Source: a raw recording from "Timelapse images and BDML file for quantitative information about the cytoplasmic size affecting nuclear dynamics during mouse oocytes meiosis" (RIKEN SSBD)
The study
Mouse oocytes with normal, experimentally halved or doubled cytoplasm were followed through meiosis I by 3D confocal time-lapse, to test how cytoplasm size affects the acentrosomal spindle and chromosome alignment.

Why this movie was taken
The file name suggests an electrofusion control with normal cytoplasm volume (inferred), for comparison with doubled-cytoplasm oocytes. One live oocyte in a single panel. Magenta: chromosomes (H2B-mCherry), partly saturated in the source. Green: microtubule-organising centres (mNeonGreen-Cep192). The spindle itself is unlabelled and may be seen side-on, tilted or end-on. The field is 53 µm wide, smaller than the cell, at 0.133 µm per source pixel. Each of the 17 frames is a maximum projection of 28 planes 1 µm apart, lightly smoothed and shrunk, with fixed contrast, so depth is lost. Only one time point in 6 was deposited. The interval is not recorded; 3 or 5 min per original time point, as in companion recordings, would give about 288 or 480 min in total (inferred). The time of nuclear envelope breakdown is not recorded. Whole-field shifts may be microscope re-centring.

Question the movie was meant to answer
How do the microtubule-organising centres and chromosomes arrange themselves over time in an oocyte with normal cytoplasm volume?

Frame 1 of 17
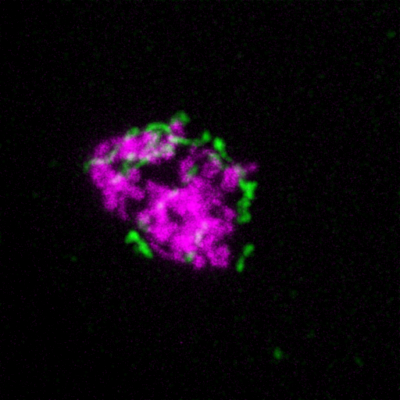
A mouse oocyte is at the start of meiosis I, and it must build a bipolar spindle without centrioles. Mouse oocytes are known to use many acentriolar microtubule-organizing centres (MTOCs) instead. PLK1 loosens these MTOCs, dynein anchored on the nuclear envelope stretches them into ribbons, and the kinesin KIF11 fragments them further only after the envelope breaks down [PMC4501430]. They nucleate microtubules and are sorted to two poles, while the paired homologous chromosomes (bivalents) are pushed and pulled toward an equator. Cep192 is a scaffold that recruits the nucleation machinery, so it marks the MTOCs, and H2B marks the chromosomes. The comparison asks whether cytoplasmic volume changes this sorting and alignment; this cell probably supplies the normal-volume reference.

Here the oocyte has not yet established two poles. Cep192 lies in curved ribbons, short rods and clumps around the rim of a chromatin territory about 20 µm across, roughly nuclear in scale, with other pieces overlying the chromatin in projection. The elongated ribbons suggest MTOCs still being stretched over a nuclear surface that is intact or has just broken down; no envelope marker settles which. The chromosomes are condensed but spread in irregular clumps around gaps, with no plate. A few faint Cep192 foci lie out in the cytoplasm, possibly MTOCs not yet recruited.

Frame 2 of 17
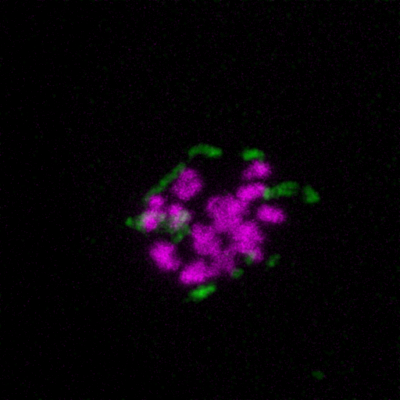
The oocyte is resolving its chromatin into compact, separate bodies, probably individual bivalents or small groups of them. Around the rim of the set, irregular clumps have become smoother blobs about 3-4 µm across, while the centre is still a fused mass. Progressive condensation, in which condensin is known to take part, would produce this. The chromatin territory also narrows from about 20 by 19 to 19 by 16 µm, but the bodies remain scattered with no plate.

The MTOCs have not chosen two poles. Cep192 appears in fewer, more separate rods around the set, including a thin one about 7 µm long, and fewer pieces overlie the chromatin. Several now stand clear of the chromosomes, the farthest by nearly 5 µm. The nuclear envelope has probably broken down, letting newly nucleated microtubules and KIF11 push MTOCs outward while chromosomes draw together, although neither envelope nor microtubules are visible. Both labels and the cytoplasmic background are much dimmer in this frame, so the apparent drop in MTOC number may reflect weaker signal, clustering or overlap in depth rather than loss.

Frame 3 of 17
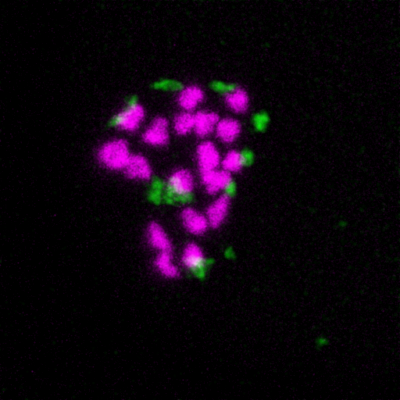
The oocyte is now in early prometaphase, with its bivalents individualised and pushed apart. The fused central mass of chromatin has separated into about 18 bodies, close to the 20 bivalents a mouse oocyte carries, although some touch or overlap in projection. The set has spread from roughly 19 by 16 µm to 20 by 25 µm, reversing the narrowing noted before, so that drawing together was only transient. In mouse oocytes, chromosomes normally individualise within about an hour of nuclear envelope breakdown, and this depends on a timely apolar mass of microtubules [PMC4501430]. Growth of such a mass probably explains the spread here, though a turn of the set could add to it.

MTOCs are becoming more compact: the 7 µm rod is no longer evident, and Cep192 sits mostly in short clumps, with a few rods about 4-5 µm long left along one edge. The largest, a granular cluster about 6 µm wide, suggests several MTOCs gathering, but it lies among the chromosomes, and other MTOCs still dot the periphery. Neither bipolar sorting nor a plate is evident.

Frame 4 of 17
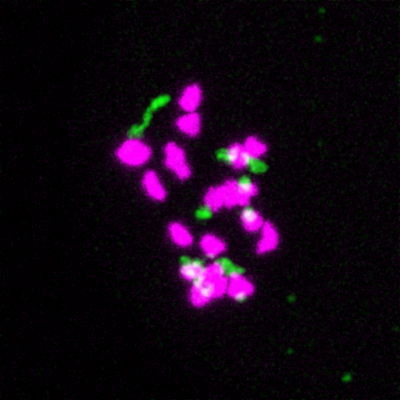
The oocyte is still in prometaphase, and its chromosomes and MTOCs are being redistributed rather than congressed. The chromosome set lengthens further, from about 20 by 26 to 22 by 30 µm, with wide gaps between bivalents and a knot of several at one end. Continued outward pushing by a growing microtubule mass, with KIF11 sliding, probably explains this, though tilting of the set could contribute. Several isolated bivalents are now elongated and point roughly along the set's long axis, perhaps from early kinetochore pulling.

The granular Cep192 cluster among the chromosomes is gone, presumably dispersed or moved. Short clumps now touch chromosomes along one flank and several gather over the end knot, while a ribbon about 8 µm long lies toward the opposite end. It may be rods joined end to end or one MTOC stretched by microtubule forces, so the compaction noted before was not uniform. The two end groups could foreshadow poles, but the MTOCs between them show that sorting is incomplete.

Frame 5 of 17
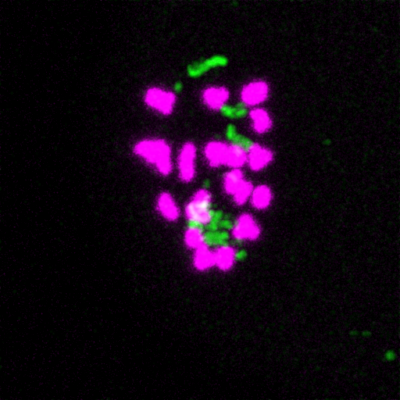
The oocyte may be starting to sort its MTOCs into two groups, although its chromosomes have not followed. Cep192 has largely left the middle of the set. A granular cluster about 6-7 µm across now lies near one end, while a 6 µm ribbon stands about 2 µm beyond the chromosomes at the other, with two shorter clumps trailing behind it. KIF11 sliding antiparallel microtubules apart, with dynein gathering MTOCs, would produce such a split, but a turn of the set could also contribute. The cluster resembles the one seen two frames ago, so it may have been hidden over the end knot rather than dispersed.

That knot has opened into separate bivalents partly ringing the cluster, some lying beyond it, so this is not yet a clean pole. The chromosome set shortens from about 22 by 30 to 18 by 25 µm, which shows that outward spreading has stopped or that the set has tilted. Chromosomes still span the whole length, without a plate.

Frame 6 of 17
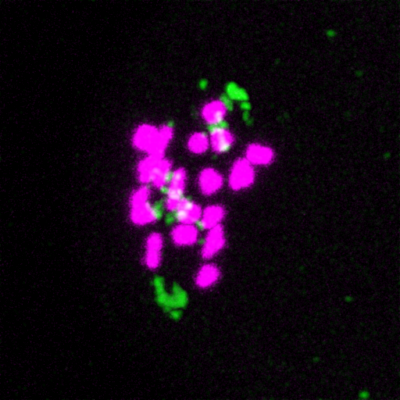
The oocyte now has a clearer bipolar outline, with an MTOC cluster beyond the chromosomes at each end. One Cep192 cluster, about 6 µm long, has cleared the bivalents that surrounded it, or they have moved inward past it. At the other end, the ribbon has given way to a clump with short trailing fragments. The two end groups lie about 28 µm apart, up from 21, while the chromosome set stays about 25 µm long. This fits poles moving outward under KIF11-driven antiparallel sliding, although a tilt could change the projected distance.

Sorting remains far from complete. About a third of the Cep192 area now lies between the ends, in a cluster of small foci about 6 µm across over the central bivalents, where MTOCs had looked sparse. It is at least as large as the outer cluster, so the earlier granular cluster has probably split, one part going poleward and the other staying among the chromosomes. An elongated bivalent, about 5 µm long, points toward the nearer pole cluster, suggesting kinetochore tension, but chromosomes still fill most of the interpolar space, with no plate. Pole formation is thus ahead of alignment, but not finished.

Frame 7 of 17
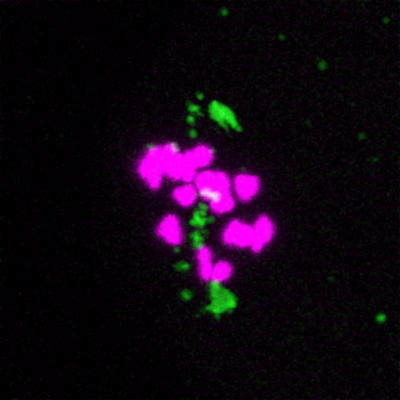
The oocyte is starting to congress its chromosomes between two consolidating poles. The chromosome set shortens along the pole axis from about 25 to 18 µm, and bivalents withdraw from one pole, leaving a chromosome-free gap of a few micrometres. Kinesin motors on the chromosome arms and developing kinetochore attachments probably drive this, although no microtubules are labelled. Congression is uneven: many bivalents bunch in the half nearer the cleared pole, while two remain against the other, one about 5 µm long and aligned with the axis as if under tension.

Cep192 at the poles is more compact: the open, curved cluster has closed into a dense mass, and the opposite one has a solid rod as its core, with a string of loose fragments beside it. Between them, MTOC fragments line up in a column about 6 µm long, over a quarter of all Cep192 here with the pieces overlying chromosomes, probably unsorted MTOCs on the spindle's microtubules. The poles lie about 24 µm apart, down from 28, so the earlier separation was not steady elongation; the axis has also turned, and tilt could shorten both distances.

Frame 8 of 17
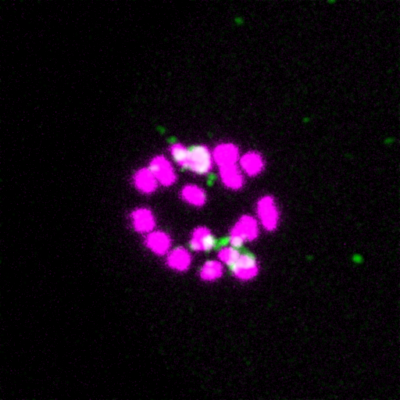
The oocyte's bivalents now form an open ring about 20 by 18 µm, with roughly 17 bodies resolved and only one well inside. Other work on mouse oocytes describes a prometaphase belt, in which chromosomes congress along the spindle surface toward the rim of the future equator [PMC12457643]. The ring fits that belt seen obliquely: chromosome arms are probably pushed to the spindle surface, while microtubules occupy the dark centre.

The two main Cep192 groups now overlie opposite sides of the ring, and their projected separation falls from about 24 to 13 µm. A spindle tilting toward the viewing axis would explain both the ring and the shortening, so this need not mean that the poles have collapsed or bound chromosomes. The column of MTOCs is gone from the middle; a short Cep192 bridge near one group may be its remnant, still being sorted. The uneven congression noted before may partly have been this belt seen more from the side.

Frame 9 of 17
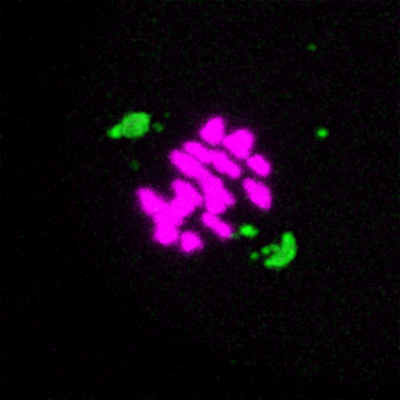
The oocyte now has a bipolar spindle seen nearly from the side, with its bivalents oriented along the pole axis but not yet gathered into a plate. Both main Cep192 clusters stand clear of the chromosomes, about 26 µm apart, close to the 24 µm seen before the ring view. This supports tilt as the cause of the apparent approach to 13 µm, rather than pole collapse followed by regrowth.

Many bivalents are drawn out to about 5 µm, roughly parallel to the axis, as expected if homologous kinetochores are being pulled toward opposite poles; attachments are not visible. The set is centred between the poles but still spans about 15 µm along the axis and 19 µm across it, so bivalents remain staggered.

MTOC sorting is nearly complete: no Cep192 remains among the central bivalents. One pole is a compact mass, while the other is a crescent with fragments on its inner side and a clump near a bivalent's end, probably late MTOCs still joining it.

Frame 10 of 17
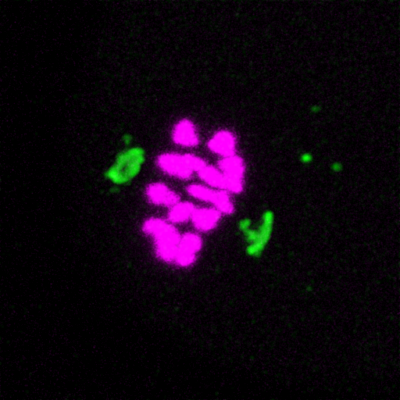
The oocyte is finishing MTOC sorting while its bivalents remain in a broad, unaligned belt. The isolated clump beside a bivalent is gone as a separate body, and the nearby pole has changed from a crescent with loose fragments to a forked structure with one limb pointing toward the chromosomes. Dynein-driven clustering has probably drawn the late MTOCs in. The opposite pole now shows a ring about 5-6 µm long around a weakly labelled centre, consistent with the broad, ring-like MTOC poles known from barrel-shaped mouse oocyte spindles; its earlier solid look may have been a matter of viewing angle.

The poles appear closer, about 20 µm apart instead of 26, and the chromosome set shortens along the axis from 15 to 12 µm while staying 19 µm wide. Because both lengths shrink in similar proportion, spindle tilt is a simpler explanation than congression. Bivalents are still staggered, several lying along the pole axis. A few Cep192 foci remain unrecruited in the cytoplasm.

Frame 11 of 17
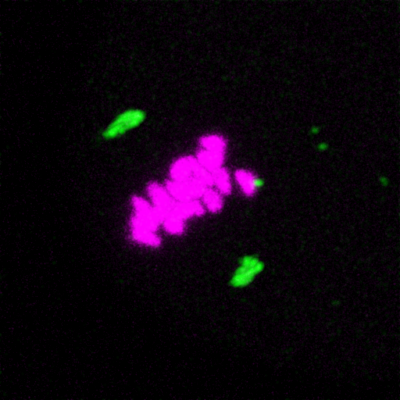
The oocyte is now truly congressing its bivalents. Most have packed into a band midway between the poles, with the set shrinking along the axis from about 12 to 8-9 µm while the poles move apart in projection, from 20 to 25 µm. Tilt alone would lengthen both, and at a similar pole distance two frames ago the set spanned 15 µm. Balanced kinetochore pulling and chromosome-arm motors probably drive this; the band is still ragged and about 18 µm wide.

One bivalent lags about 3-4 µm off the equator, toward one pole, with a Cep192 focus touching its outer side. A late-arriving cytoplasmic MTOC may be disturbing its attachment, but the contact could be overlap in depth.

Both poles are compact bars, 5-6 µm long and roughly perpendicular to the axis. The forked limb has probably merged into its pole, while the ring may now be seen edge-on. The axis has also turned by about 20°.

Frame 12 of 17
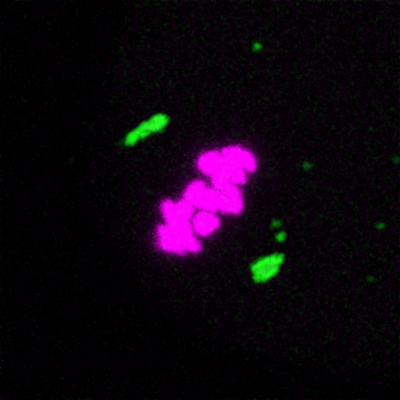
The oocyte has brought its lagging bivalent back into line, so all resolved chromosomes now lie in one band midway between the poles. The band's main body has not tightened: it is still about 9 µm along the axis and 18 µm across, with notches between groups and a rounded bivalent on its pole-facing edge. Congression is therefore near completion but no flat metaphase plate exists yet.

The laggard's return suggests that its attachment was corrected, or that chromosome-arm motors pushed it inward. No Cep192 now touches a chromosome; two foci lie a few micrometres from the nearer pole, and one may be the former contact moving poleward with dynein, though its identity cannot be traced. The contact was seen at one sampled time only, so whether that MTOC disturbed the bivalent, or merely passed it, is unknown.

The poles hold about 24-25 µm apart, suggesting spindle length has settled. One is a thin bar about 7 µm long and the other a broader, loosely filled patch, as expected if wide, disc- or ring-like poles are seen at different tilts. Several cytoplasmic MTOCs remain unrecruited.

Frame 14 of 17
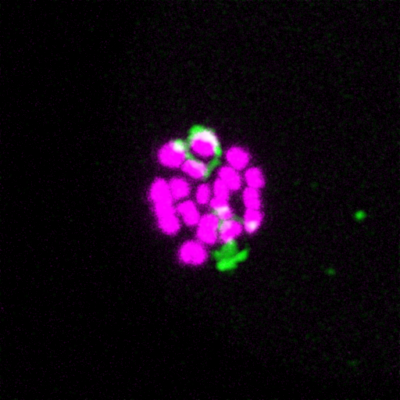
The oocyte has loosened its chromosome band and then filled its spindle equator, while the spindle has tipped well toward the viewing axis. Midway through the interval the poles were still about 25 µm apart, yet the band had thickened from about 10 to 12 µm along the axis. One bivalent again stood about 3 µm off the equator, close to where the laggard had been and with no Cep192 touching it. Alignment was therefore not yet stable, and this bivalent shows that MTOC contact is not needed for such a displacement.

That same view showed the bar-shaped pole opening into a ring about 7 µm long, which supports the idea that the bar was a ring seen edge-on. The other pole had gained a tail of granules, probably the late foci being drawn in by dynein.

Now about 18-19 bivalents are resolved over an area about 16 by 18 µm, and several lie inside the outline, whereas the earlier open ring held only one. The prometaphase belt has thus probably matured into a filled, disc-like arrangement; its flatness cannot be judged from this angle. The poles project only about 14 µm apart and overlie the bivalents, which tilt explains better than pole collapse. One is still an open ring; the other is branched, with fainter Cep192 strands over nearby bivalents. No homologue separation is evident.

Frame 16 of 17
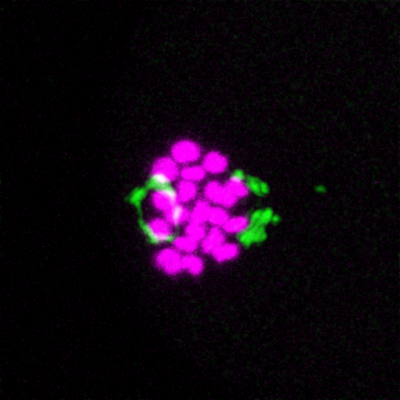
The oocyte has turned its spindle as a unit so that one pole faces the nearby cell edge, while its bivalents stay between two poles, as expected of a late prometaphase or metaphase I spindle still waiting to segregate. The pole axis has swung by roughly 70° in projection if the ring-shaped pole is the same one as before, nearly all of it in the first half of the interval. The edge is visible as the limit of faint cytoplasmic Cep192 background: both poles lay about 9-10 µm from it, and now the ring pole is about 6 µm away and the other about 17 µm. Mouse oocytes normally move the spindle to the cortex pole-first and mostly enter anaphase with it perpendicular to the surface [PMC6168559], so this turn probably prepares polar body formation; actin, its usual driver, is unlabelled, and whole-cell rotation cannot by itself change the pole distances from the edge, although tilt could.

About 20 bodies, near the full bivalent count, fill an area about 13 by 18 µm, and the poles project only 13-14 µm apart. Bivalents now show through the Cep192 ring, whose centre looked empty midway through the interval. Continued tilt explains this better than lost alignment, though real shortening cannot be excluded.

The ring has apparently widened from about 7 to 9 µm, while the opposite MTOCs form two groups separated by a gap. Both poles thus look like broad, discontinuous assemblies, probably flattening as microtubules spread across the spindle ends. No homologue separation is evident.

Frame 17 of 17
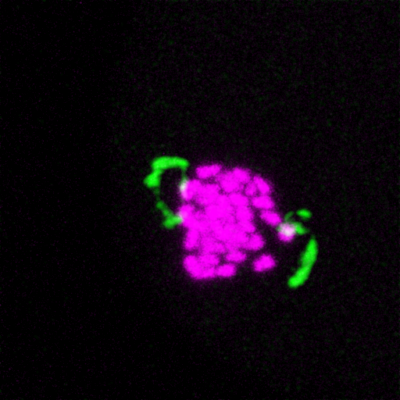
The oocyte has just entered anaphase I, with homologous chromosomes starting to separate. The roughly 20 rounded bivalents, 3-4 µm across, have been replaced by well over 25 smaller bodies, about 2-3 µm, crowded together. Tilt is an unlikely cause, because no earlier tilt broke the individualised bivalents into bodies this small. Other oocytes in this study, with doubled cytoplasm, break up in the same way within a single time point at the end of their recordings, and another ends with two separated sets. In mouse oocytes, APC/C activation is known to free separase, which cleaves arm cohesin so that homologues part while sister chromatids stay paired.

No clear gap yet divides two sets, so separation is very early, or is hidden by an oblique spindle. Two bodies stand apart on the side facing one pole, one overlying Cep192; they may be leading homologues or poorly aligned chromosomes.

The poles now project about 20 µm apart, up from 13-14, through reduced tilt, spindle elongation or both. One keeps its discontinuous ring, nearly 10 µm long, and still faces the nearby cell edge, about 6-7 µm away in projection, so that the division is set up near the surface as a polar body requires. The other is a 7 µm bar with separate fragments. MTOCs therefore form broad poles without fully merging.

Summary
The oocyte builds a two-poled spindle without centrioles by gathering many MTOCs into two groups, then balances its bivalents between them and begins to separate homologues. Times are inferred, taking 18 or 30 min per frame; meiosis I lasts 8-12 h in mice [PMC5797964], so the longer scale fits better. At first, Cep192 ribbons rim the chromatin. By frame 3 (36 or 60 min), about 18 bivalents are individualised and spreading, probably pushed by growing microtubules. MTOCs begin splitting into two groups by frame 5 (72 or 120 min). Frame 6 shows a cluster beyond each end of the chromosomes, but about a third of the Cep192 still lies between them. Bivalents form a belt-like ring in frame 8 (126 or 210 min) and lie along the pole axis in frame 9. They congress into a ragged band in frames 11-12 (180-198 or 300-330 min), with poles about 24-25 µm apart; a laggard rejoins by frame 12, but a bivalent stands off again in frame 13. The spindle then tilts and, by frame 15, turns so that one pole faces the nearby cell edge. By frame 17 (288 or 480 min), the bivalents have broken into smaller, more numerous bodies, which is early anaphase I. KIF11, dynein, actin and kinetochore forces are inferred from other work.

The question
The movie largely answers this for one cell. In this presumed normal-volume oocyte, MTOCs go from perinuclear ribbons (frame 1) to two loose groups (frames 5-6), then to compact opposite poles (frames 9-12) that look broad and ring-like (frames 10 and 13-17). Chromosomes scatter, form a belt (frame 8), and align only after the poles are recognisable (frames 11-12), so pole formation precedes alignment. Side-on frames 9 and 11-13 show this best. Projection and tilt make pole distances in frames 8, 10 and 14-17 unreliable. Anaphase onset rests on chromosome number and size, because no gap is visible yet, but doubled-cytoplasm oocytes from the same study break up in the same way at the end of their recordings. With one cell, unlabelled microtubules and no confirmed interval, the movie cannot show how cytoplasmic volume affects timing or alignment.

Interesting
1. One pole becomes an open, discontinuous Cep192 ring (frames 13-17). Its long axis steps from about 7 to 10 µm between frames 14 and 15, then changes little. MTOCs may line the rim of a broad spindle end and spread late. The ring shape is fairly certain; the widening is less so because of tilt. Measuring the ring in 3D with labelled microtubules, with or without dynein inhibition, would test this.

2. A Cep192 focus touched the lagging bivalent in frame 11, and the contact was gone when it aligned in frame 12. A late MTOC may transiently disturb attachment, but in frame 13 a bivalent stood off at nearly the same place with no MTOC touching it, which weakens that idea. Confidence is low. Inspect the original planes at full time resolution, then laser-ablate such foci.

3. Between frames 14 and 15 the spindle turns so that its ring-bearing pole lies about 6 µm from the cell edge and the other about 17-18 µm, before anaphase. This fits pole-first positioning for polar body formation [PMC6168559]. Confidence is moderate, because the edge is read from faint background in projection. A membrane or actin label in 3D, with actin inhibition, would test it.

